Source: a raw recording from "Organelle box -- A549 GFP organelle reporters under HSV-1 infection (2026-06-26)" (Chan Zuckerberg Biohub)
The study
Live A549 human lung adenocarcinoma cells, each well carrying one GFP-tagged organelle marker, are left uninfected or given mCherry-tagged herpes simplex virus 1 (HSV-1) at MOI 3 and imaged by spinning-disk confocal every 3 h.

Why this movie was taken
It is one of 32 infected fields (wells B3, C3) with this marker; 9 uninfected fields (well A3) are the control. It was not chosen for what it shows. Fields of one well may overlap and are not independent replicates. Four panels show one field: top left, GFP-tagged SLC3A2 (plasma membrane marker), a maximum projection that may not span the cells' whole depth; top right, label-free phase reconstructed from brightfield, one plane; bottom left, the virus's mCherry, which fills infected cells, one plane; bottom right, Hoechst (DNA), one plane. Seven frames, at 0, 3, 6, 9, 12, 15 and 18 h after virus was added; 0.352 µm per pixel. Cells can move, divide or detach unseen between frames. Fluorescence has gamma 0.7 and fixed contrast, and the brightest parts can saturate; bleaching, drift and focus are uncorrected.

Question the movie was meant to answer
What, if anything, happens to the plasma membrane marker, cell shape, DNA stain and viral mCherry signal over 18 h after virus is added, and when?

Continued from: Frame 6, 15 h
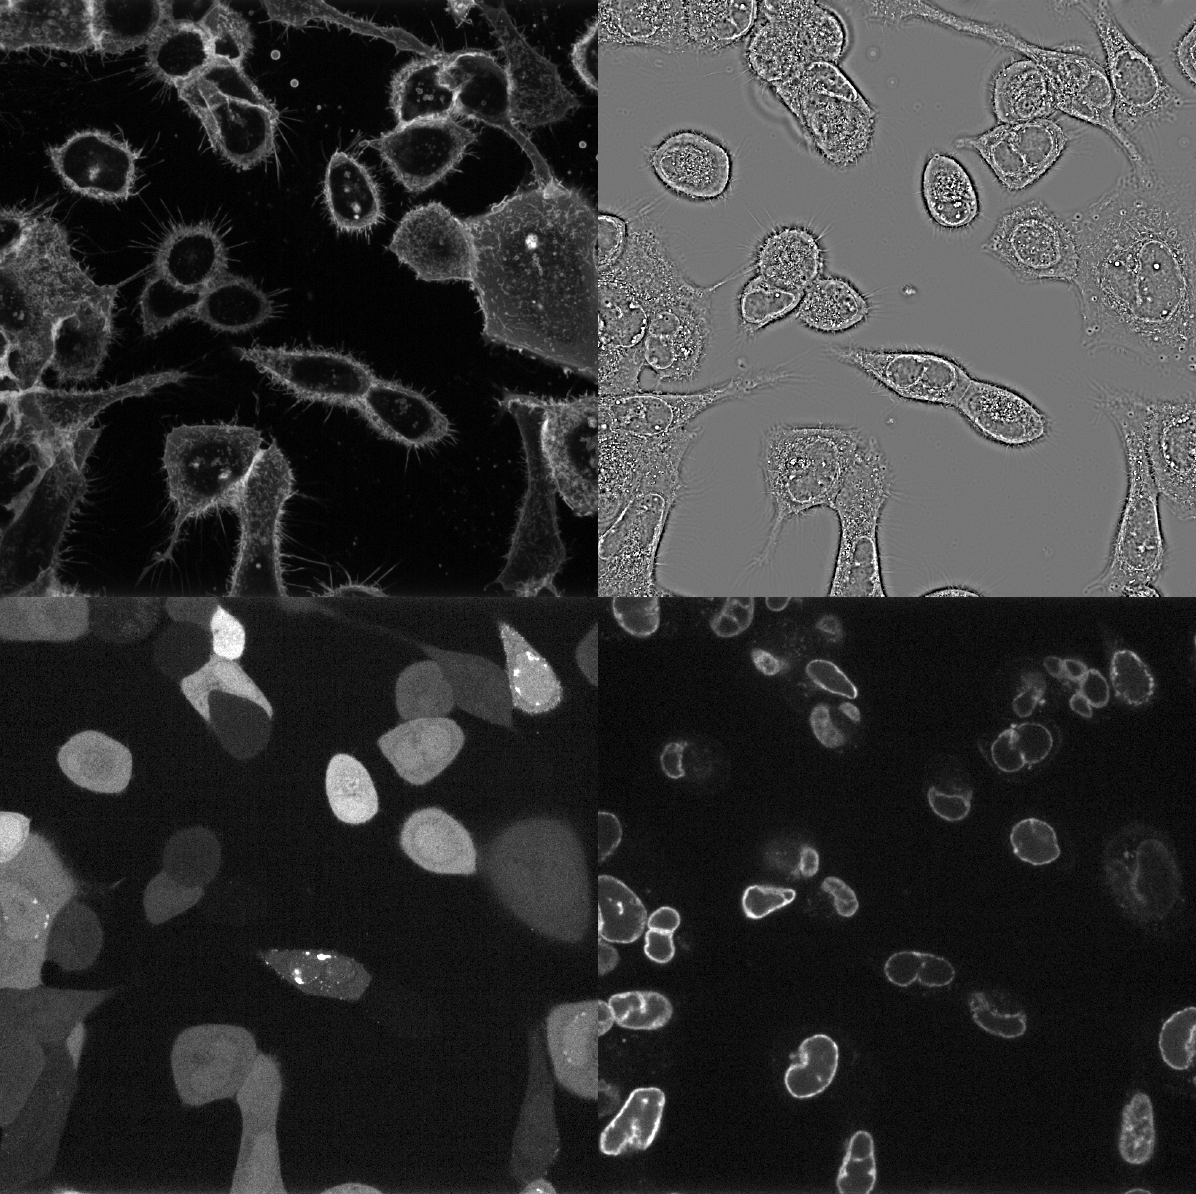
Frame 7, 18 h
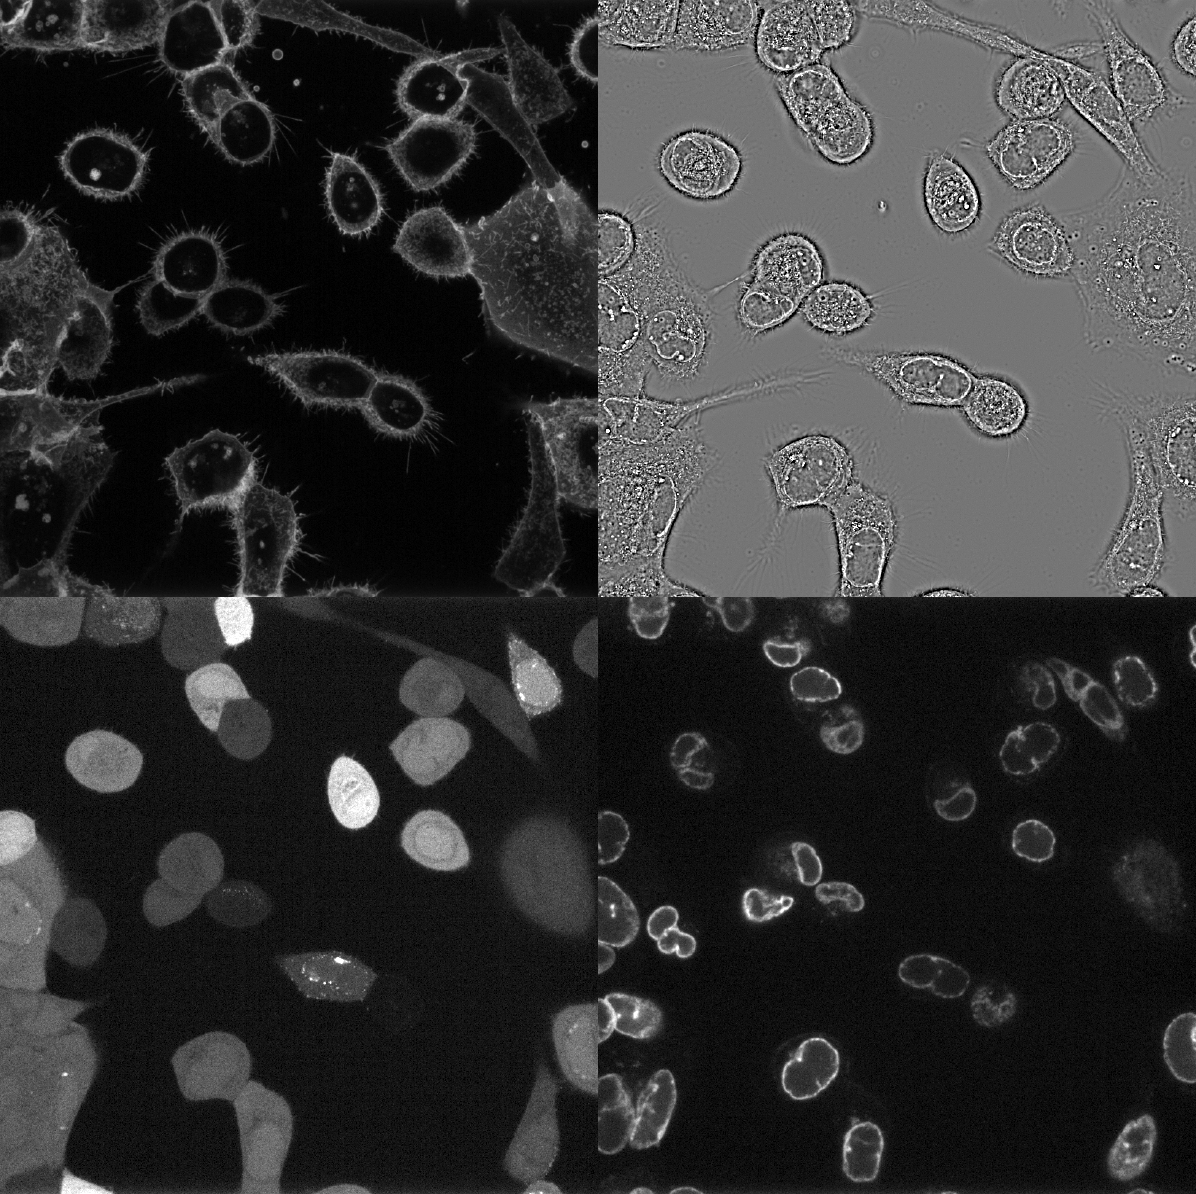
By 18 h, late infection combines continued viral expression with renewed rounding, but the cells remain intact enough to retain cytoplasmic mCherry. The late starters climb most: the last cell of the trio now carries faint mCherry with puncta, through slow expression or later infection, and its upper neighbour brightens. The isolated oval cell rises further, while the rounded cell at upper left and the large flat cell hold level. The punctate cell's partner stays almost mCherry-free, yet has rounded up with its DNA in a coarse network, so reporter level still does not set cell shape or nuclear state.

The slender lower cell has largely lost its DNA septum, leaving a rimmed oval, as if its replication compartments had merged like its neighbour's. That neighbour has rounded too, and its nucleus is less indented.

Rounding is not universal: a broad mCherry-positive cell now occupies the lower left edge. SLC3A2 bodies persist in the broad lower cell and condense into one compact spot in the rounded cell at upper left, while the large flat cell's cluster has shrunk to a small spot, so such bodies can be short-lived. Borders and spikes still carry the marker but are dimmer: mean SLC3A2 brightness over the area it covers is about a third below its starting level, a loss not seen in uninfected fields. Reduced host protein synthesis or marker turnover could cause this.

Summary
HSV-1 turns A549 cells over to viral gene expression and reorganises their nuclei, while most cells keep an intact, attached surface through 18 h. At 0 h SLC3A2 outlined a flat, nearly continuous sheet covering about 86% of the field. By 3 h the cells were retracting without detectable mCherry, and by 6 h most were narrow or rounded, spiky and joined only by tethers, covering less than half. Reporter first appeared faintly in about a third of cells at 6 h and filled most by 9 h. Late starters and some bright cells kept rising to 18 h, while others levelled off from 12 h.

DNA moved to the nuclear rim in several cells at 6 h, in one before clear reporter. Many nuclei had rims and septa by 9 h, and some septa later disappeared. In other cells, viral replication compartments merge and enlarge as chromatin moves to the rim (PMC6832731); the same process probably acts here, but no viral DNA or protein marks it. Shape remained dynamic: the large cell re-spread by 9 h, others re-spread or regained contact by 12 h, and some rounded again by 18 h. SLC3A2 stayed on borders and spikes but dimmed, with internal-looking bodies in some cells from 12 h.

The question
This movie answers the timing clearly, and the uninfected fields tie the changes to infection. Retraction is visible at 3 h and strong at 6 h, also in infected fields from both wells; three uninfected fields instead spread to cover more than 90% by 18 h, their nuclei multiplying and showing no comparable DNA rims. No division is seen here, and nuclei do not increase. Viral mCherry is detectable at 6 h, widespread at 9 h and brightest in many cells at 15–18 h. DNA moves to the rim in several nuclei at 6 h and many from 9 h. SLC3A2 redistributes with cell shape and remains at the surface, but its mean brightness over the area it covers falls by about a third by 18 h, unlike in controls. Total marker per cell cannot be judged, because the projection may miss upper membranes. All controls come from one well, and they cannot separate viral gene expression from other effects of the inoculum.

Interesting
1. The large cell contracted by 6 h, then re-spread by 9 h and stayed spread while mCherry-positive. Early retraction may therefore be reversible and separable from late gene expression. I am confident of the shape change, not its cause. Compare UV-inactivated virus while imaging actin and focal adhesions frequently.

2. Nuclear change can run ahead of reporter. The oval cell has rimmed DNA at 6 h with mCherry barely above background, then becomes one of the brightest cells. The elongated punctate cell's partner has displaced DNA by 9 h and a coarse network at 18 h, yet stays almost mCherry-free. Slow reporter, stalled infection or stress could explain the second cell. Confidence is moderate. Stain ICP4, ICP8 and cleaved caspase-3, and take z-stacks.

3. mCherry puncta enlarge in the elongated cell from 9 to 15 h, the largest about fourfold in area, and persist at 18 h, while many neighbours stay diffuse. Reporter aggregation or lysosomal trapping is possible. I am confident of the puncta, unsure of their identity. Test with LAMP1 labelling, photobleaching and an mCherry-only control.

